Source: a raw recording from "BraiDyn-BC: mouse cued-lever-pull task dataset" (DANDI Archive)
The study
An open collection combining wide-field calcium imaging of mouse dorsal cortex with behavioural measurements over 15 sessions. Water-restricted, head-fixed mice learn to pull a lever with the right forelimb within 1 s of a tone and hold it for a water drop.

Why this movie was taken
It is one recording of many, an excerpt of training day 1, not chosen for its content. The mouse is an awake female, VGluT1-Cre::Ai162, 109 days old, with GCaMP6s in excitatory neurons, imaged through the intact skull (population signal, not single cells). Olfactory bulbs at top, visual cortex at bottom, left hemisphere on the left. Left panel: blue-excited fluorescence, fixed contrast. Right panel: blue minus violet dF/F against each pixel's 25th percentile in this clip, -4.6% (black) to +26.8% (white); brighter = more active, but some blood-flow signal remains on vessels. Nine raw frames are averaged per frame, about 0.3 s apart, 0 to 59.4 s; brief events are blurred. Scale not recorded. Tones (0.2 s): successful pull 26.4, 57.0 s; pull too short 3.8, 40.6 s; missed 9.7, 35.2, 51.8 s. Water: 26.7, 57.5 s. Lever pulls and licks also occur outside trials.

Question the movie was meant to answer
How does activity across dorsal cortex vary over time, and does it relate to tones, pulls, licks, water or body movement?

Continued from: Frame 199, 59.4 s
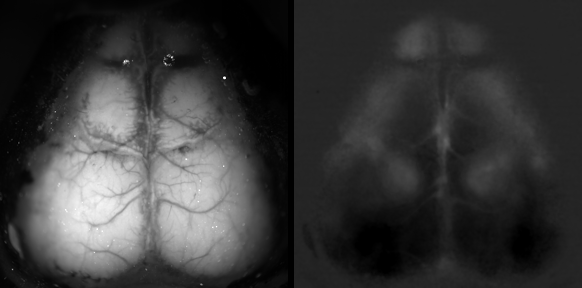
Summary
Excitatory populations in dorsal cortex switch between recurring, mostly two-sided network states that follow what the mouse is doing. When it licks or pulls, the mid-cortical patches, probably limb or trunk somatosensory cortex, rise with the olfactory bulbs: all 11 recorded lick bouts show it (for example 3.3, 9.3, 15.0, 33.6, 35.7, 51.0 s), and the longest pulling episode drives the patches to about 25% at 21.6-21.9 s. When no lick or pull is recorded, visual-led bursts (6.0, 7.5, 18.0, 46.5, 54.6, 56.4 s) and frontal bursts (12.6, 38.1 s) appear, often with the patches near or below baseline. Both networks can be active together (21.3, 33.6 s). GCaMP6s follows abrupt rises well but smooths decays; bursts may stop almost everywhere at once (6.6-6.9, 45.6 s) or wind down from front to back (22-23, 34 s). The bulbs often stay strong over a quiet frontal cortex after movement (48.3 s), probably with sniffing.

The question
Partly answered. Activity varies within fractions of a second, by region and mostly without tones. Its clearest link is to movement: patch activity tracks recorded body movement over 2 s bins (correlation about 0.7), visual and frontal activity only weakly (about 0.2). Tones have no consistent effect: activity preceded those at 9.7, 26.4, 51.8 and 57.0 s, the 9.7 s tone evoked nothing visible, and the lateral foci at 57.0 s began before that tone. A small patch rise after the missed 51.8 s tone is one case. Pull, water and licking overlap in both rewarded trials. Pulls without licking (29.0, 42.5 s) left the left patch stronger, as right-forelimb input would, but other pulls were two-sided and the 33.4 s licks also favoured the left, so limb specificity is not shown.

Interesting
1. The somatosensory patches stay out of broad visual or frontal bursts (7.5, 18.0, 46.5, 56.4 s) and join once a pull or lick begins (47.1, 57.6 s). Limb areas may be gated by inhibition or lost thalamic drive when the mouse is still. The pattern is fairly certain, the cause is not. A same-day rest recording of this mouse has similar brief bursts without tones or water, but there the patches often join. Some GCaMP6 mouse lines have abnormal brief cortical events, usually weak in visual cortex (PMC5604087), so electrical recordings should check these bursts. Then align to body video and silence somatosensory thalamus.

2. The midline sinus flares with every lick bout, rises within one or two frames and does not flare with the pull at 42.5 s. Brain motion during licking is the likely cause, with moderate confidence; it warns that some licking-related signal near vessels is not neuronal. Compare the violet channel and a GFP control mouse.

3. Visual cortex sometimes loses left-right matching: the left leads at 50.4 s, the right at 56.1 s, then both are active at 56.4 s. Monocular visual cortex is also less two-sided in other mice (PMC6510533). Each side may receive partly separate input, or one may be delayed. Confidence is moderate. Measure lags at the full frame rate, track both eyes, and repeat in darkness and with callosal silencing.

